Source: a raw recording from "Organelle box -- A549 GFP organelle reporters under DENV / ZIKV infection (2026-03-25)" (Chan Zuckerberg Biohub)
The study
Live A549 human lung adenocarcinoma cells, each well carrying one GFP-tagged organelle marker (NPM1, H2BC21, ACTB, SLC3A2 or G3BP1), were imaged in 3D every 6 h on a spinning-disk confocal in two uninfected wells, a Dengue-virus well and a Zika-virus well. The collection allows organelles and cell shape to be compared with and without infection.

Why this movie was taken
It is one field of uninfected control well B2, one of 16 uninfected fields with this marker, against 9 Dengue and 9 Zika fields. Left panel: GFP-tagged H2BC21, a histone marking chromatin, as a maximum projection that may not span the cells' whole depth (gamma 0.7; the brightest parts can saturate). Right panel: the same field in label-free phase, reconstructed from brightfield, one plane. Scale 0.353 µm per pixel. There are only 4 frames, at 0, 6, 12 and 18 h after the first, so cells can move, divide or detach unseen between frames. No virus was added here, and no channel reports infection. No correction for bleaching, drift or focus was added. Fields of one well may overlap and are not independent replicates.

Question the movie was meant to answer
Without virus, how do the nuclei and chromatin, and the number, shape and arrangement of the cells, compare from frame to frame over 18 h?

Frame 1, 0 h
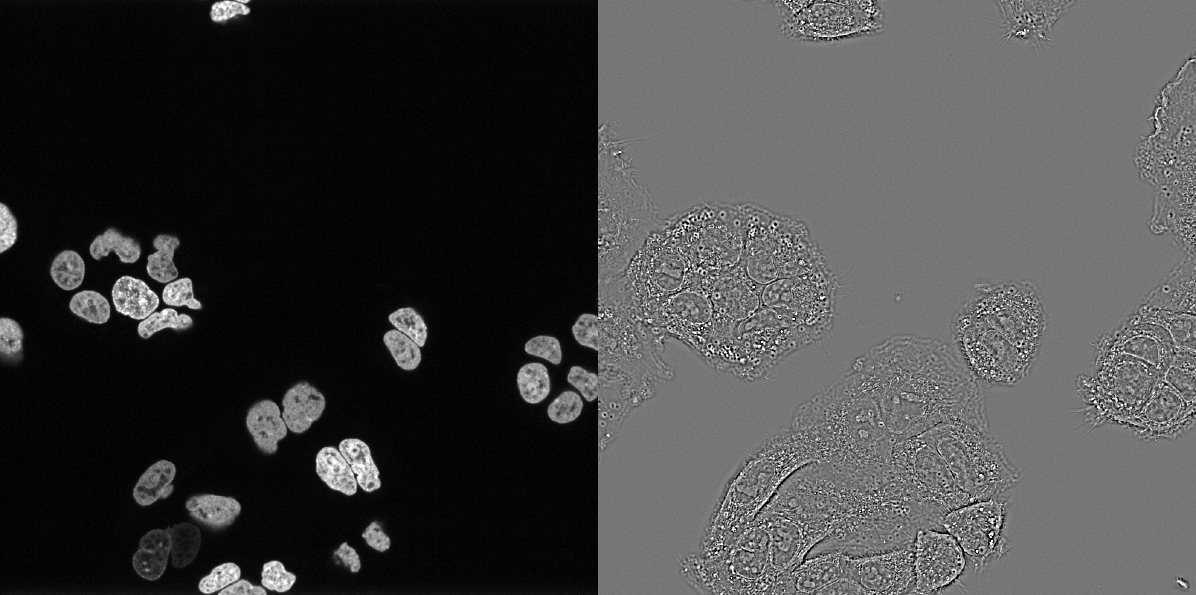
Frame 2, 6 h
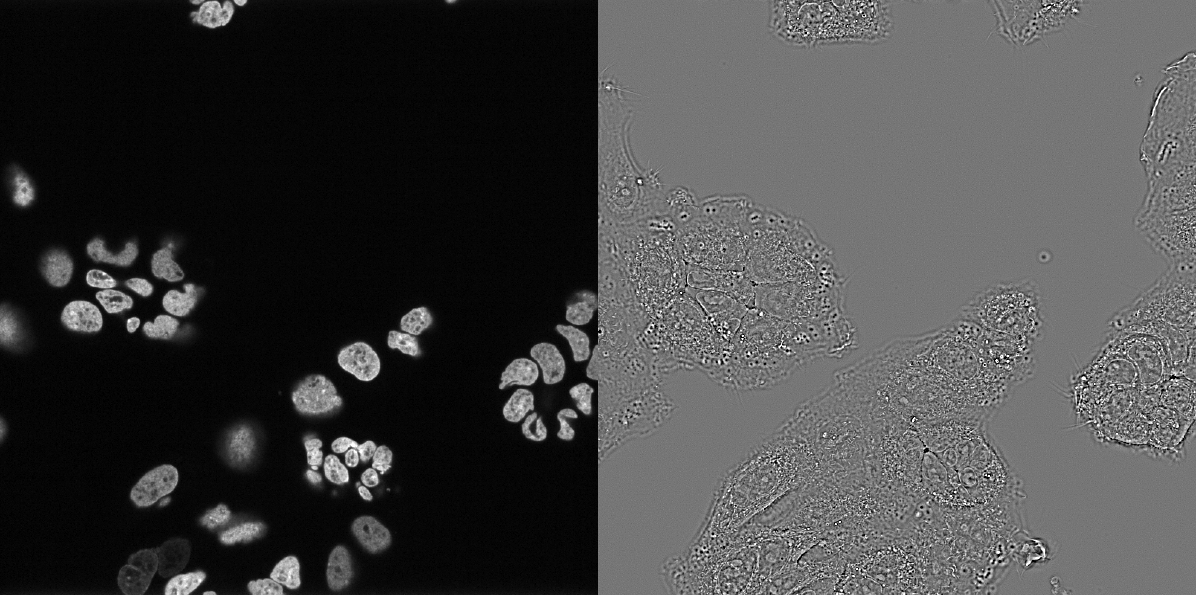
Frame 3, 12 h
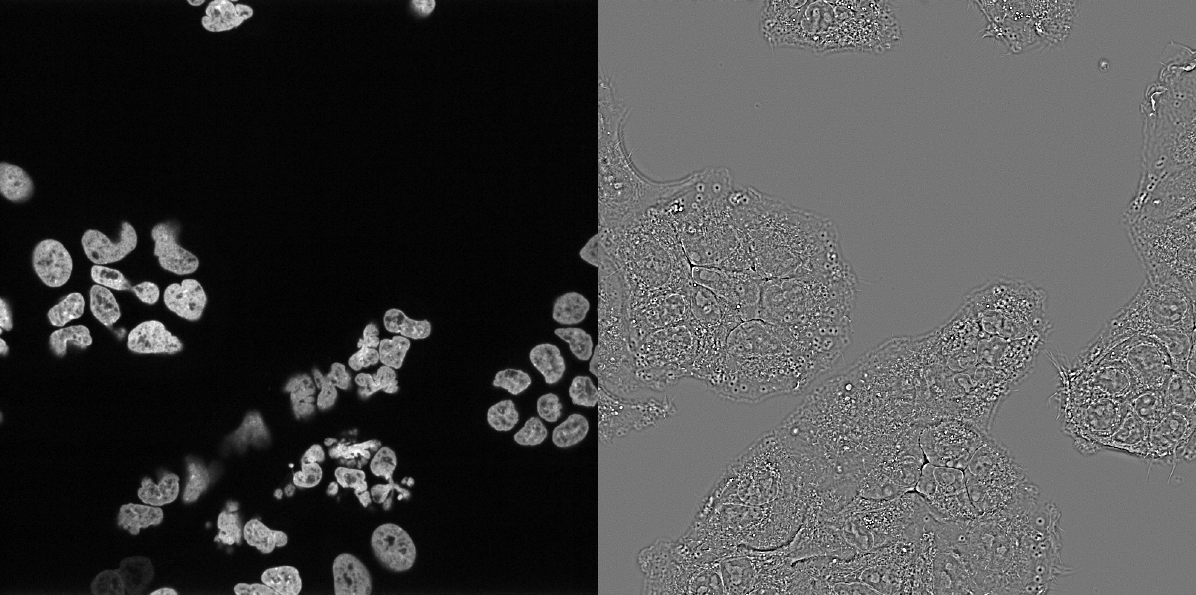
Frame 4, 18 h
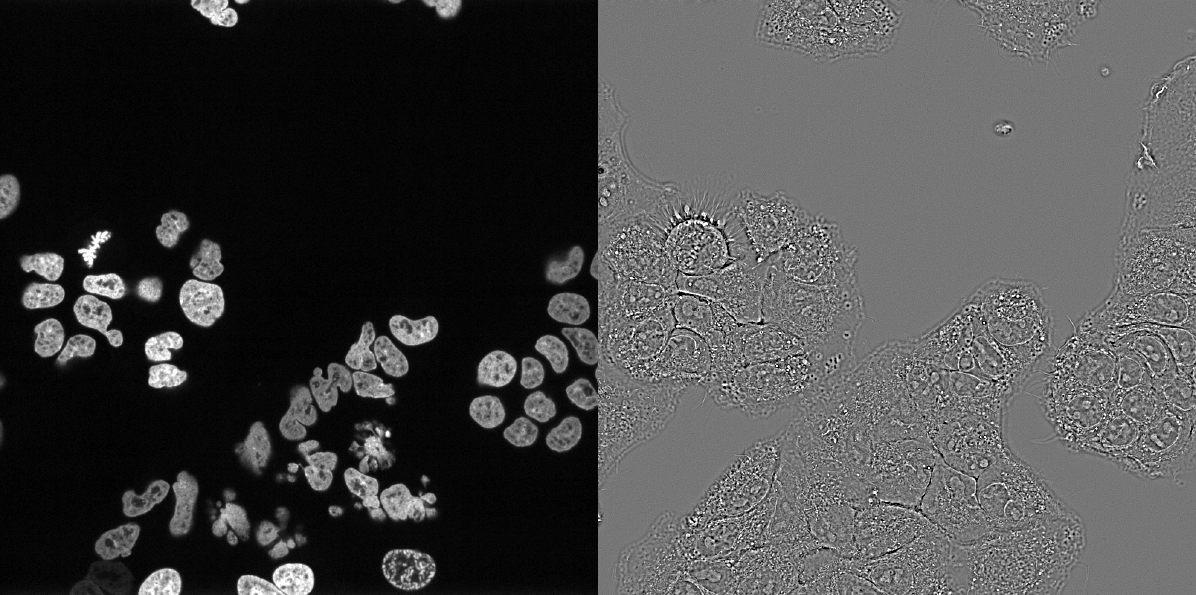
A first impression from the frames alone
A tightly apposed bright pair becomes about ten small nuclei, then a more disordered set linked by strands. Seen: two large nuclei with a flat shared face at 0 h, about ten mostly smooth nuclei with nucleolus-like gaps by 6 h, then at 12 h extra tiny bodies, strands and a Y-shaped link. One inference is that a binucleate cell pooled its chromosomes and centrosomes into a multipolar mitosis, forming many nuclei at once. The second step is less expected: smooth nuclei at 6 h become stranded and more fragmented at 12 h, suggesting later stretching, envelope rupture or another mitosis.

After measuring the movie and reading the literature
Two touching nuclei become many small nuclei
In one field of uninfected lung cancer cells, two large touching nuclei were replaced within six hours by about nine small nuclei lying in at least three walled-off territories, which then became more lobed and broken up over twelve hours; faulty cell division is the likeliest cause, but the division itself was not filmed.

What cannot be tested comes first. No division was filmed, and no spindle, membrane or lamin label exists, so the cause of this event is inferred. The one available test for whether the starting pair was two cells or one binucleate cell is weak.

What is seen. In one cluster in one of six movies, two large nuclei with a flat shared face at 0 h are replaced at 6 h by about nine smooth nuclei with nucleolus-like gaps. At 12 h there are tiny bodies, a Y-shaped strand and a shredded nucleus, and at 18 h a rosette. Total H2B changes by -4% over the first interval and is 33-37% above the start at 18 h, consistent with the small nuclei coming from the pair.

The first reader missed the phase panel. At 6 h two borders make three territories (p 0.002 and 0.007), and a third border is present at 12 h (0.0035). A border between the top and right parts was not detected in any frame, so four cells is a guess. H2B is shared about 1:1:2.

Two neighbouring cells, each dividing badly, is slightly preferred (about 0.5) over one binucleate cell with a multipolar spindle (about 0.4). The dark line between the nuclei is p=0.03 where I traced it but 0.08 when placed automatically and 0.07-0.10 when shifted; 3 of 22 interfaces reach 0.05. The near-quarter shares fit both two bipolar divisions and one tetrapolar division.

Repetition. Of 14 apposed pairs that could be followed in six movies, two gave four or more bodies at 6 h, the main pair and one in uninfected A2_6; only the main pair gave eight or more. The A2_6 set is four lobed groups with shares of 0.23-0.27, and no shredding, though only one of its five borders passes 0.05.

The later fragmentation is real at 12-18 h but its onset is uncertain. The 6 h frame is the softest in every movie, and faint specks were already there; projection may also merge or hide nuclei. One further pair in this field goes from compact to fragmented, and a petal-shaped nucleus of unknown origin occurs in a Zika-well field. Lobing, stretched bridges and envelope weakness cannot be separated. Apoptosis is unlikely.

Nearest print: HeLa H2B imaging already shows multipolar divisions giving multinucleated cells, bridge micronuclei and later budding. This adds one coarsely timed, untreated A549 example, with no new mechanism.

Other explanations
(1) One binucleate cell, multipolar mitosis (about 0.4). For: equal bright nuclei, several territories, many micronuclei; 0 h line not specific. Against: near-equal GFP shares, whereas multipolar shares are usually unequal. Not excluded.
(2) Apoptosis (about 0.05): against it, smooth 6 h outlines, nucleolus-like holes, spread bordered cells and GFP not falling by 18 h; no caspase test possible.
(3) A further mitosis at 6-12 h (about 0.1): no rounding or condensed figure; but a middle/top border not seen at 6 h is present at 12 h, so not excluded.
(4) Envelope rupture or cytoskeletal pulling (about 0.3 as a contributor to step two): no lamin or envelope label, untestable here.
(5) Projection or focus alone: cannot produce nine smooth bodies or the sharp shredded nucleus, but can hide specks at 6 h, merge overlapping nuclei, and distort counts and GFP sums (about 0.05 as the sole cause of step two).
(6) Fragments from elsewhere: GFP balance argues against at 6 h (-4%), but the rise to 18 h (+33 to +37%) could include a small contribution.

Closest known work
Nearest: PMC2851613 (opened), HeLa H2B-GFP with and without hydroxyurea, every 20 min. Same: multipolar mitosis gave multinucleated cells (29/39 tripolar, 16/16 tetrapolar), bridge-derived micronuclei, and 147/344 buds arising long after mitosis. Differs: drug, cell line, fine timing, and no late petal-shaped shredding in the passages read. Left as new: one untreated A549 example, timed only to 6 h.
PMC2289843 (opened): unequal chromosome shares in multipolar mitoses. PMC3208627 (opened): H2B-labelled binucleate cells, induced by cytochalasin B, enter mitosis, some multipolar. PMC12863304 (opened): paclitaxel, multimicronuclei always after division, deformation also in interphase. PMC13325660 and PMC9957731: search abstracts only, spontaneous multipolar mitosis and nuclear fragmentation in polyploid giant cancer cells.

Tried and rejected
Least-cost path test: 0.36, uninformative. Interface test on all candidates: main pair p=0.08, 3 of 22 below 0.05, so not a usable binucleate/neighbour classifier. Border and share measurements on A2_6 in checks used misread crop coordinates (borders p 0.46-0.74; shares 0.28/0.25/0.31/0.16) and were replaced by a check. Interface darkness scores were mixed. Small-object counts per field were confounded by cell number and focus, so no infected/uninfected comparison is made. GFP as ploidy rejected: expression varies and the projection may be incomplete.

